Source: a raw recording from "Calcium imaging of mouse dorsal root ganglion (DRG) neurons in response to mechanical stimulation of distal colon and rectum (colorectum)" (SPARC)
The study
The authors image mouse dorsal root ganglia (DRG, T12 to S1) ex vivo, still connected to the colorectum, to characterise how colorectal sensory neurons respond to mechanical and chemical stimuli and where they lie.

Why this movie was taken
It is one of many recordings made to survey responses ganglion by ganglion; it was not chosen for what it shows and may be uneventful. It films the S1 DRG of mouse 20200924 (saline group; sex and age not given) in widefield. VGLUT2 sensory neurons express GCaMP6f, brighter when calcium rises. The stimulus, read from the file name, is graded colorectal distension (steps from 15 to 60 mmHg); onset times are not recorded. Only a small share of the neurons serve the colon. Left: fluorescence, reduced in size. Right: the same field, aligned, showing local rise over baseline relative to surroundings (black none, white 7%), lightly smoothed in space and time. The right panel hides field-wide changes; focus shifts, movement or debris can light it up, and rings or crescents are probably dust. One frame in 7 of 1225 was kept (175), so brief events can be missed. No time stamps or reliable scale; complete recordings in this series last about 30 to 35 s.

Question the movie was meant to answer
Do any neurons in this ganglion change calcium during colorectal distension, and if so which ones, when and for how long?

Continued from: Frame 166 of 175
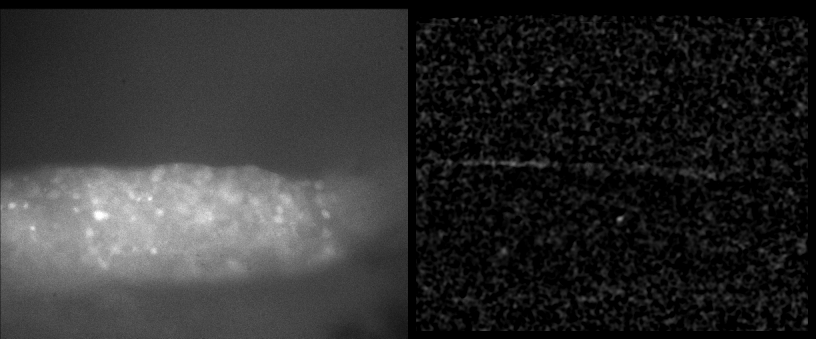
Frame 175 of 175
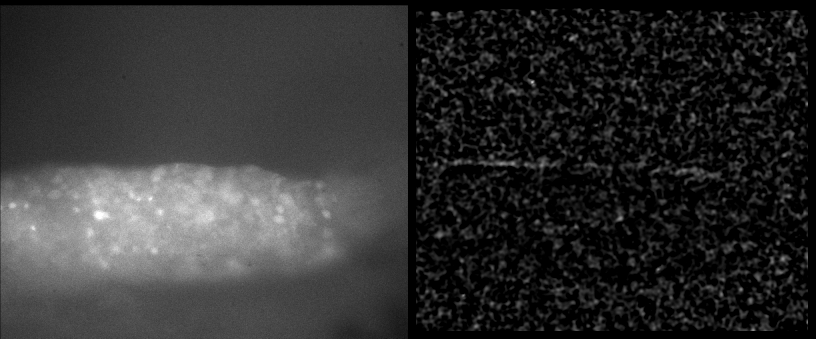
The mid-ganglion soma's prolonged calcium elevation dips but does not end. Its GCaMP6f signal strengthens once more within roughly half a second, to about 7% above baseline, probably from a few further spikes, then falls by nearly half over about another half second. It stays above baseline and seems to rise again in the last moments, though flicker is greatest there. Renewed firing explains this pattern better than slow extrusion alone. The ganglion shifts slightly just as the signal falls, and the margin and a speck outside strengthen, so displacement may exaggerate the dip.

The soma beyond the bright cluster brightens again late in the recording, with its decay unseen; part of that may follow the shift. No other neuron clearly joins.

Across the recording, the first bursting neuron gives the clearest transients, all starting during the first two of four increasing pulls on the ganglion, and is the best candidate for a distension-evoked response. The mid-ganglion soma is most active after the last load has been released, so it is more probably spontaneous or an after-effect. Without a pressure trace neither can be assigned a threshold.

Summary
The S1 ganglion houses sensory somata whose axons run from pelvic organs to the cord. Spikes that invade a soma open calcium channels, so GCaMP6f brightens, then dims as calcium is buffered and extruded. Times assume about 35 s in total.

The ganglion was pulled four times, further each time (about 1 : 1.6 : 2.2 : 3.2), for about 5 s each with about 1.6 s of slack between: frames 8 to 31, 40 to 64, 73 to 96 and 105 to 129. This matches the lab's published series of 15, 30, 45 and 60 mmHg for 5 s each (PMC6513768). A neuron toward the far end fired two bursts in the first pull and one in the second, then stayed silent. A lower-margin soma fired in short bouts in the second, third and fourth pulls, and weakly in slack periods. A soma beyond the bright cluster fired around the third pull. A mid-ganglion soma became active from about frame 89 and most strongly after the last release.

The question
Yes: a few neurons change calcium, and one is probably distension-evoked. The far-end neuron rose 10 to 16% (frames 17 to 39 and 45 to 50), starting about 1 to 2 s after each of the first two pulls. In a second recording of this ganglion the same cell repeats this pattern, which few random time shifts match (about 2%). The lower-margin soma and a broad lower-edge soma (frames 73 to 96 especially) are weaker candidates. The lower-edge site is more active under load in all three recordings, but lies where displacement adds signal. The beyond-cluster and mid-ganglion somata fire without regard to load and look spontaneous or after-effects. The far-end lower-margin spots follow displacement. Pressure was not recorded, so step values and colonic identity are inferred.

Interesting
1. The ganglion's own movement records the stimulus. The four-step pattern recurs at the same frames in two other distension recordings of this ganglion and is absent from a mucosal-shear recording of another ganglion. Confidence is high for timing, moderate for pressure values. A synchronised pressure trace would confirm it.

2. The far-end neuron responds to the weakest loads and not the strongest. Blur is too slight to hide such bursts. Published low-threshold afferents answer all four pressures and high-threshold ones only the higher three (PMC6513768), so it fits neither class. It could adapt, answer a contraction triggered by early filling, or fail to conduct spikes to the soma. Confidence is high for the silence, low for the cause. Presenting the steps in reverse or random order, with gut-motility imaging, would separate these.

3. The lower-margin soma's bouts shift between recordings: mainly the second load here, mainly the fourth in the other. This could be a high-threshold afferent firing a few unreliable spikes, or spontaneous firing. Confidence is low. Many repeated steps and no-distension controls would decide.

